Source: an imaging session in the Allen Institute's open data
# When the moving scene drops out, VIP cells in area RL climb

A mouse sat before a black screen that filled with moving dots every second and a half. On one trial in five the wide field of dots stayed away and only a small central patch appeared. Inhibitory cells of a single genetic class, watched in four visual areas at once, treated this gap in opposite ways. In primary visual cortex (V1) and the anterolateral area (AL) they rose with each wide field and sank without it. In the rostrolateral area (RL) they responded weakly to the wide field and climbed when it was missing, falling back when it returned. In the anteromedial area (AM) they answered the dots but were governed far more by the animal's arousal.

These cells, the VIP interneurons, are often pictured as relaying one arousal signal to the whole cortex. That shared signal was plain here. On top of it, each imaged site had its own visual preferences and its own fluctuations. The evidence comes from one session in one mouse, with one site per area, so a difference between "areas" may be a difference between local neighbourhoods.

## The cells and the experiment

VIP interneurons, named for the vasoactive intestinal peptide they make, mainly inhibit other inhibitory cells, especially somatostatin cells, which inhibit them in return. Active VIP cells therefore tend to release nearby excitatory neurons from inhibition. Other work shows that V1 VIP cells are recruited by running, favour small gratings over large ones (Dipoppa et al., 2018, Neuron), and are excited by faint gratings but suppressed by strong ones (Millman et al., 2020, eLife). AL, RL and AM are higher visual areas of the mouse's dorsal stream, associated with motion and navigation.

The mouse was a six-month-old male whose VIP cells made the calcium indicator GCaMP6f. Two depths per area, between 126 and 230 micrometres, were imaged about 9.5 times a second for 69 minutes. They held 67 distinct active cell bodies: 19 in V1, 14 in AL, 16 in AM and 18 in RL. There was no task or reward. The mouse mostly sat still, moving forward faster than 1 cm/s for under 2% of the time.

It first saw small gratings at many positions, then two minutes each of full-screen gratings, plain grey and black. Then came 2,024 one-second dot trials, separated by half a second of black. Of these, 396 showed a uniform wide field, 1,232 showed a wide field around a patch moving in another direction, and 396 showed the patch alone. The patch was about an eighth as wide as the field. Usually all the dots, or 60% of them, moved together. Activity is given as a percentage change in fluorescence, which compares only roughly between bright and dim cells, or in standard deviations of a cell's own signal.

## RL cells climb in the gap

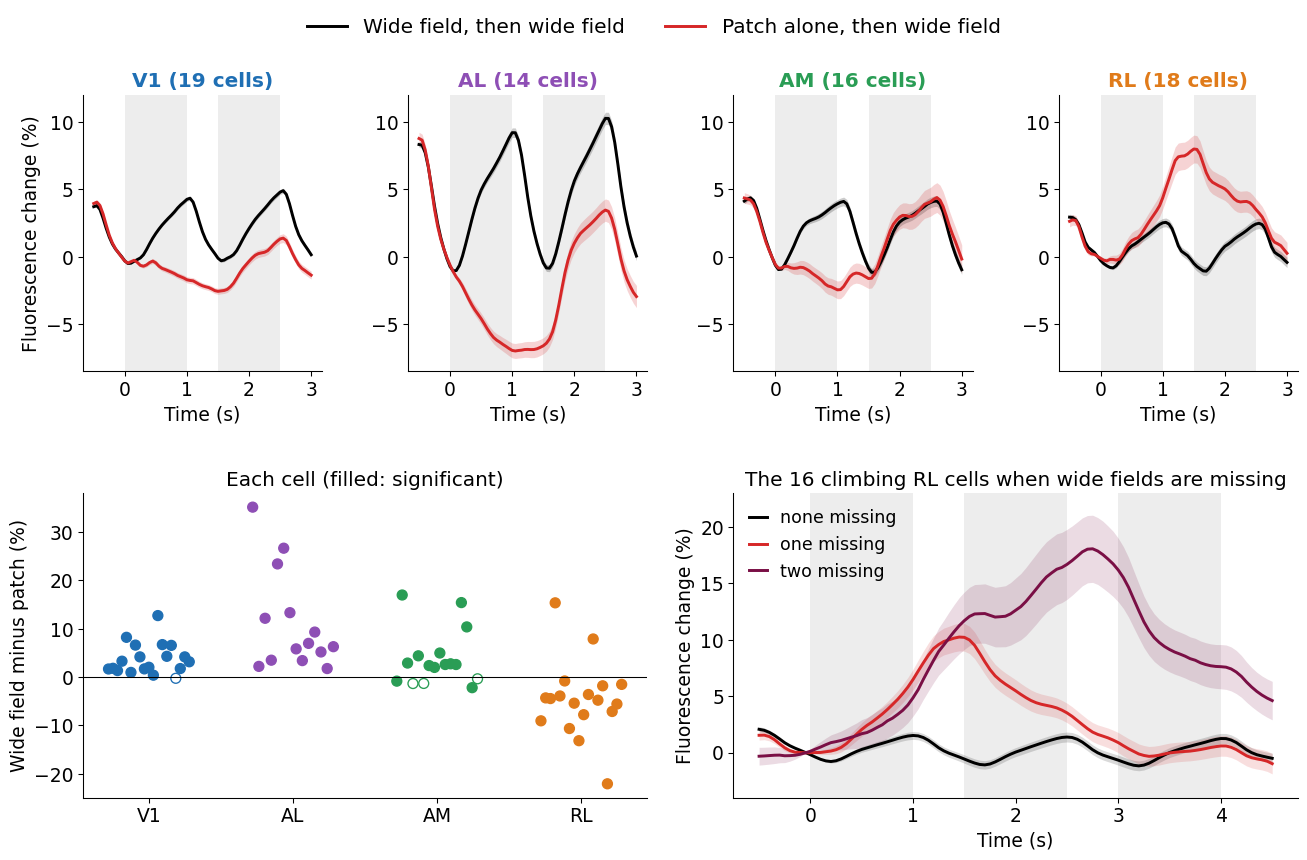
*Average activity with and without the wide field. Grey bars mark the trials, and shading shows standard errors.*

The wide field drove 18 of 19 V1 cells, all 14 AL cells and 11 of 16 AM cells more strongly than the patch alone. The median difference was about 3% in V1 and AM and 7% in AL. These cells reached half their response in 0.4 to 0.5 seconds, with no reliable order among the three areas.

In RL, 16 of 18 cells did the reverse. Only two of the 49 cells elsewhere shared this preference, both in AM. The RL response was slow. It reached half height 0.9 seconds into the trial, outlasted the patch, and peaked near 1.5 seconds, just as the next wide field arrived. The 16 climbing cells gained about 10% on average after one missing field and 18% after two in a row. Nine AM cells also rose during a second missing field, as though running the same process more slowly.

The split between RL on one side and V1 and AL on the other held when the mouse was still, in both halves of the session, and whether or not the surrounding glow was subtracted. AM was less settled, with five cells preferring the gap when the mouse was still. The split also appeared in fine VIP processes: 22 of 42 in RL preferred the gap, against 2 of 51 in V1 and AL. The RL cells were not blind to the screen, since ten of the 16 had an excitatory receptive field on it. The pupil widened by about 29% during the dark gap, but trials with more dilation had slightly smaller climbs.

The climb resembles the ramp that VIP cells produce when a familiar image is omitted from a regular sequence (Garrett et al., 2020, eLife). Here it showed no sign of reflecting a growing expectation. It was as large after one preceding wide field as after eight or more, and it was present from the earliest gaps. It shrank by about 40% over the sequence, but the cells' whole signal faded too, and relative to their other activity it changed little. A recent study likewise attributes cortical ramps to relaxation from the previous stimulus (Huang et al., 2026, Science Advances).

A plausible mechanism is a rebound from inhibition that each wide field renews. In keeping with a rebound, 13 of the 16 cells overshot the level they held in prolonged darkness. The wide field was not purely inhibitory, however, because seven of them rose slightly while it was on. Losing light may be enough: on the one occasion when grey turned to black, all 18 RL cells rose, as did every AM cell. No trial was wholly blank, so missing motion, missing light and a slow response to the lone patch cannot be fully separated. The climb did not depend detectably on the patch's direction or coherence, which makes the last option less likely.

## A plain grey screen drives V1 and AL cells harder than the dots

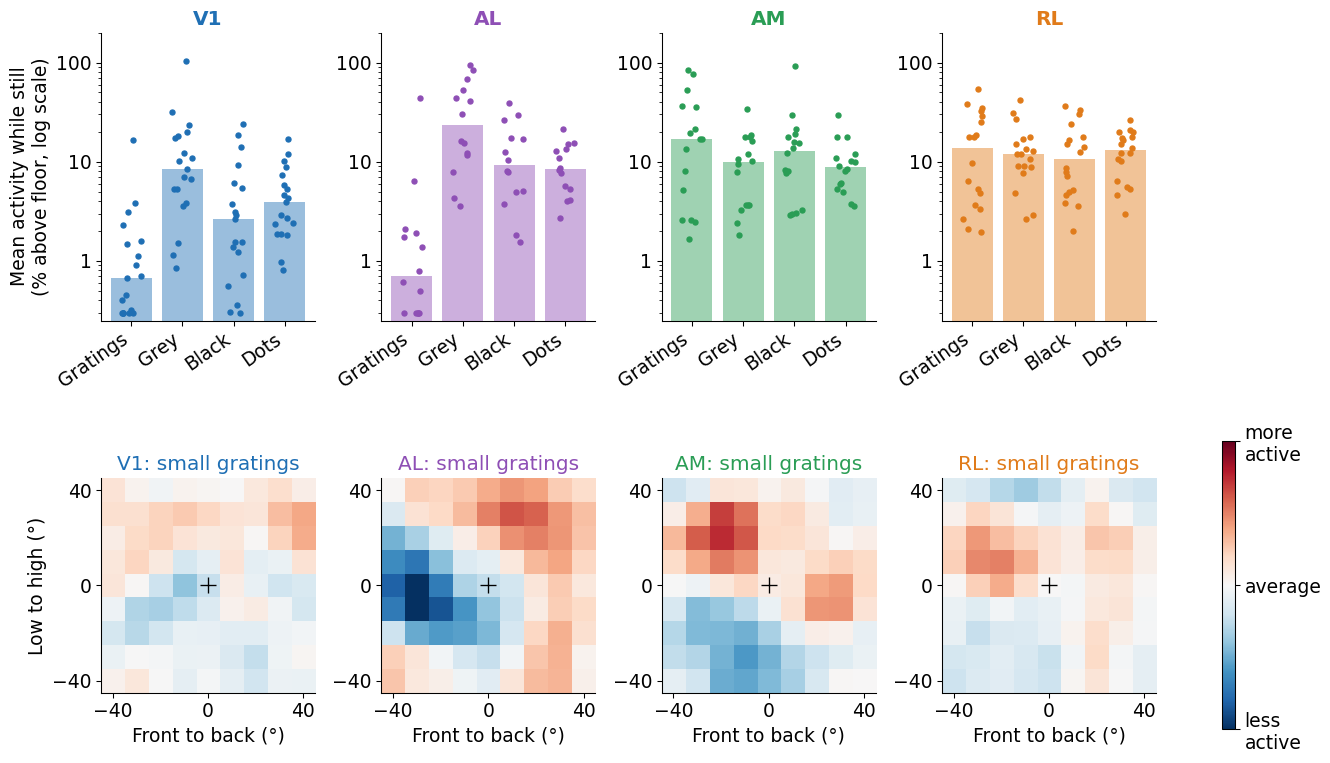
*Top: sustained activity under four displays; points are cells and bars are medians, with values below 0.3% drawn at the bottom. Bottom: where small gratings raised or lowered activity, relative to the average position. The cross marks the screen centre.*

Full-screen, high-contrast gratings nearly silenced V1 and AL. The median cell in both areas sat about 0.7% above its floor, its low resting fluorescence. On plain grey, with the pupil at much the same size, the median rose to 8% in V1 and 23% in AL. On black it fell to 3% and 9%. Grey exceeded black in 30 of these 33 cells, and in 25 it exceeded even the peak of the average dot response.

AM and RL showed no such shutdown. Only 15 of their 34 cells were less active during the grating period than on grey, although 11 dipped briefly with each grating.

AL was also easily suppressed by small gratings. Eleven of its 14 cells had a suppressive zone, mostly about 30 degrees in front of the screen centre. The strongest feature of the AM and RL maps was instead an excitatory zone, in front of and above the centre, though about half the AM cells had a suppressive zone too.

Suppression by strong gratings is established for V1 VIP cells, and inhibition from somatostatin cells is its likely source. This session suggests that the suppression is deep in AL too and much weaker in AM and RL. It also qualifies the dot response. Bright dots on black add light, and V1 and AL cells may partly be responding to that. Dots with no common direction, shown on only 44 trials, evoked about 80% of the response to fully coherent motion. Grey and black each had just one long presentation, with grey directly after the gratings, so rebound may inflate the grey values; AL's activity roughly halved over the two minutes. Even so, 29 of the 33 cells were still above their black level late in the grey period.

## Three areas favour backward flow, while forward flow rouses the mouse and AM

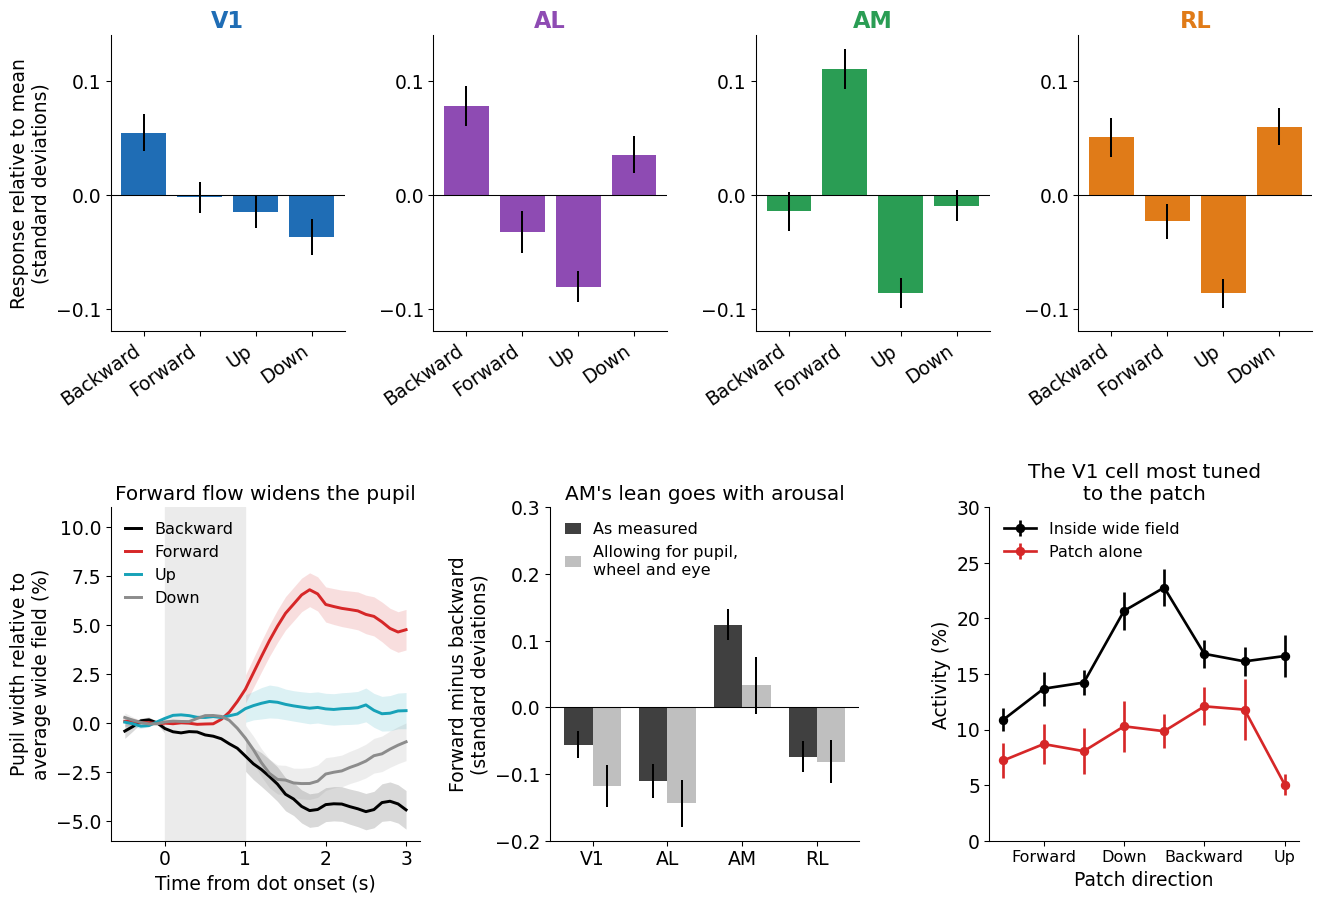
*Top: each area's response to four wide-field directions. Backward means front to back, as the world moves when a mouse runs. Bottom: the pupil after each direction, each area's lean before and after allowing for behaviour, and one V1 cell's tuning to the patch. Error bars and shading show standard errors.*

Light cannot be the whole story, because 54 of the 67 cells distinguished among wide-field directions of equal brightness. Full coherence also gave higher activity than 60% coherence in 38 cells, and lower activity in six. The tuning of single cells was modest, yet together they identified which of four directions was shown on 69% of held-out trials, where chance is 25%. Each area alone reached 45 to 49%.

V1, AL and RL leaned toward backward flow. Across those areas, 19 cells significantly preferred backward to forward motion and five preferred the opposite. This agrees with the front-to-back bias that Millman and colleagues found in V1 with faint gratings, and it appeared here in a mouse that hardly ran. AM went the other way: eight cells preferred forward to backward motion, and two the opposite. The three higher areas also shared a vertical bias. Downward motion beat upward in 22 of their cells and lost in one, while V1 split five to six.

The mouse itself reacted to direction. Its eye drifted with the dots on 73% of backward and 84% of forward trials. Forward flow also roused it. The wheel moved on 16% of forward trials against 7% for the other directions, and the pupil ended about 9% wider than after backward flow, even when the wheel stayed still. Eye, pupil and wheel signals alone identified direction on 45% of trials.

After allowing for those signals, 55 cells were still tuned, and the backward and downward biases persisted. AM's forward lean, however, shrank by about three quarters and was no longer reliable, with four cells favouring forward motion and five backward.

VIP cells probably inherit the backward and downward biases from the excitatory neurons they pool, although the sites viewed different parts of the screen, and that alone could shift their preferences. AM, like AL, responds especially strongly to coherent motion (Sit and Goard, 2020, Nature Communications). One guess is that flow opposite to what the animal's own advance would produce is alerting. This session cannot tell whether AM's cells help to raise that alert or merely report it.

## The surround strengthens V1's signal about the patch

Only the V1 site had receptive fields concentrated near the screen centre, and only V1 cells clearly registered which way the patch moved. Nine of 19 did so inside the wide field, against none of the 48 cells elsewhere. V1 identified the patch's direction on 40% of trials, again with chance at 25%.

A surround might be expected to drown out so small a stimulus. Instead, direction tuning for the patch was nearly twice as deep inside the wide field as alone, averaged over all V1 cells. The wide field probably lifts these cells toward threshold, where a weak local input has more effect on their firing. The calcium indicator's own nonlinearity could contribute.

The population did not flag conflict between centre and surround. V1's response was 0.35 standard deviations when the two moved in opposite directions and 0.34 when the field was uniform. Only two cells, one in V1 and one in AM, responded consistently more to conflicting trials, and three V1 cells responded less. Ten cells did vary with the angle between the two motions, so particular combinations may matter to individual cells.

## Arousal dominates AM and reaches RL weakly

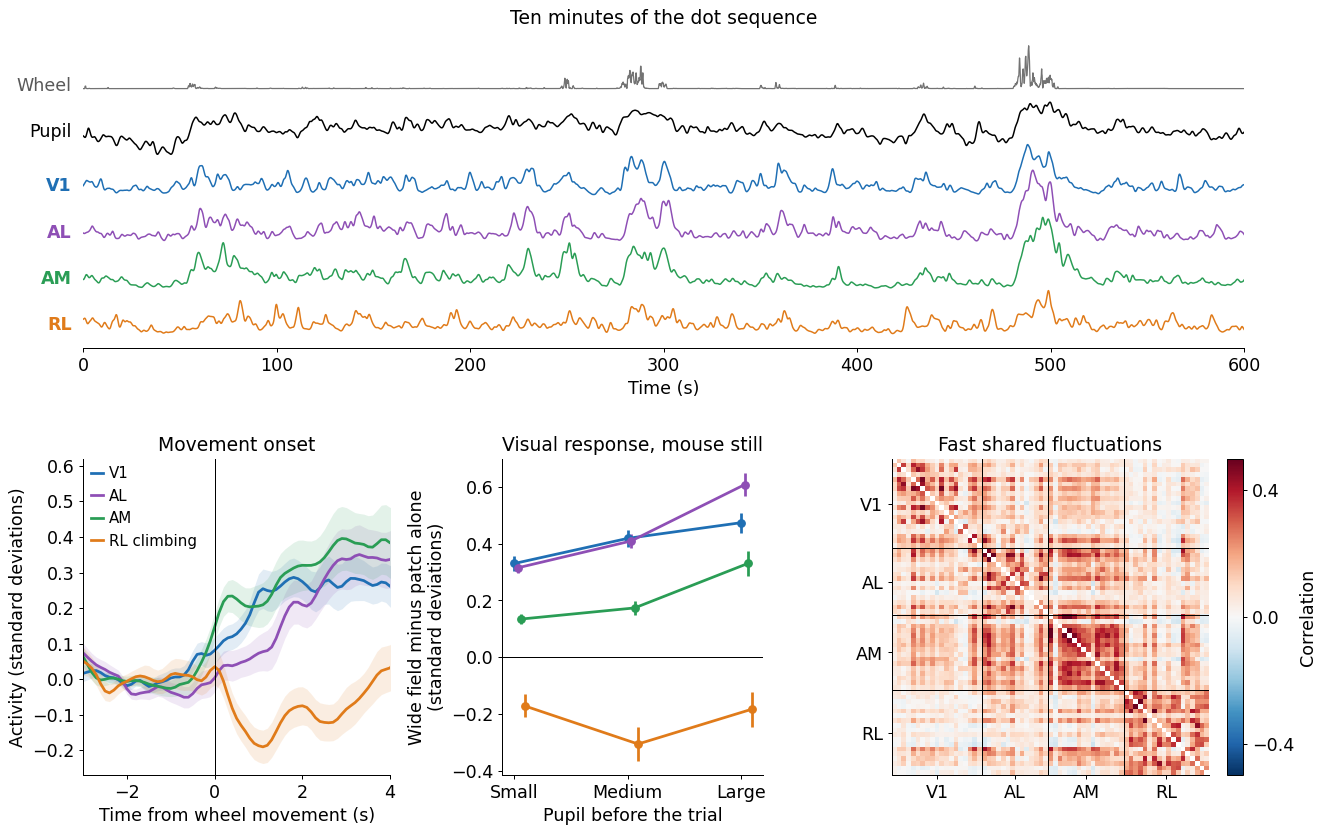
*Top: wheel movement, pupil size with its stimulus-driven changes removed, and mean activity. Bottom: responses to movement, visual responses at three pupil sizes, and correlations between all pairs of cells. The orange curves in the lower panels are the climbing RL cells.*

Once stimulus effects were set aside, 57 of the 67 cells rose with pupil size and four fell. The median correlation was 0.56 in AM, 0.47 in AL, 0.38 in V1 and 0.22 in RL. In the typical AM cell, pupil and wheel movement predicted 36% of the variation in held-out activity, while the dots predicted under 1%. Behaviour predicted 27% in AL, 11% in V1 and 9% in RL, and the dots no more than about 5% in any area's typical cell. AM's coupling to the pupil stayed strong when the wheel was still (0.44), whereas V1's fell to 0.16.

Visual responses were also larger during arousal. In the still mouse, from the smallest to the largest third of pupil sizes, the wide-field response grew 1.4-fold in V1, 1.9-fold in AL and 2.5-fold or more in AM, where it started very small. The RL climb showed no consistent growth. A wider pupil admits more light, which may explain part of the gain.

The areas joined a movement at different times. Across 60 onsets of wheel movement, mostly fidgets, AM rose within the first half second. V1 reached half its rise at about 0.6 seconds, not reliably later than AM, and AL lagged at about 1.6 seconds. The climbing RL cells first dipped, by 0.16 standard deviations around one second. They thus ran against the other areas for movement as well as for dots.

Pupil size is known to track acetylcholine and noradrenaline input to cortex (Reimer et al., 2016, Nature Communications), which probably supplies the common rise. A uniform chemical signal would not by itself produce an early rise in one area and a dip in another. Direct motor-related input to AM and local inhibition in RL are plausible additions, but neither was measured.

## Slow fluctuations are shared widely, fast ones mostly locally

Over many seconds, VIP cells in different areas were almost as correlated as neighbours, at 0.34 against 0.42. Part of this came with bouts of movement, and in the still mouse the values were 0.21 and 0.31. Over about a second, with the mouse still and the average stimulus response removed, neighbours were twice as correlated as distant cells, at 0.20 against 0.09. Neighbours thus kept an advantage of about 0.1 at both timescales, and it was the widespread part that was mainly slow. The fast coupling barely weakened across 300 to 400 micrometres within a site. It held between the two depths (0.18) and survived allowance for pupil, wheel and signs of brain motion.

The climbing RL cells formed a particularly separate group, correlating at 0.22 with one another and 0.03 with V1. Shared local excitation, or coupling among VIP cells, could make each group release its own patch of cortex from inhibition as a unit.

A few cells ignored these borders. Five, spread over all four areas, correlated across areas at 0.32, equally in both halves of the session. They responded promptly to movement, by 0.27 to 0.44 standard deviations against a median of 0.04 for the rest. They were picked out after the fact, so they only hint at a subtype with common long-range input. One was among the two RL cells that did not climb. Both of those lay in the deeper RL plane and followed the pupil closely, like AM cells.

## What this suggests about the circuit

In this mouse, VIP cells combined a slow, widespread arousal signal with signals specific to their neighbourhood. If their activity disinhibits excitatory neurons, as it does in other experiments, then V1 and AL are released while a bright, weakly patterned scene is present. AM is released when the animal stirs, and RL when the scene falls away into darkness. That consequence is an inference, since neither excitatory nor somatostatin cells were recorded. Whether the climb belongs to RL itself, or to a VIP subtype that happened to dominate this site, needs more animals and more sites within each area.

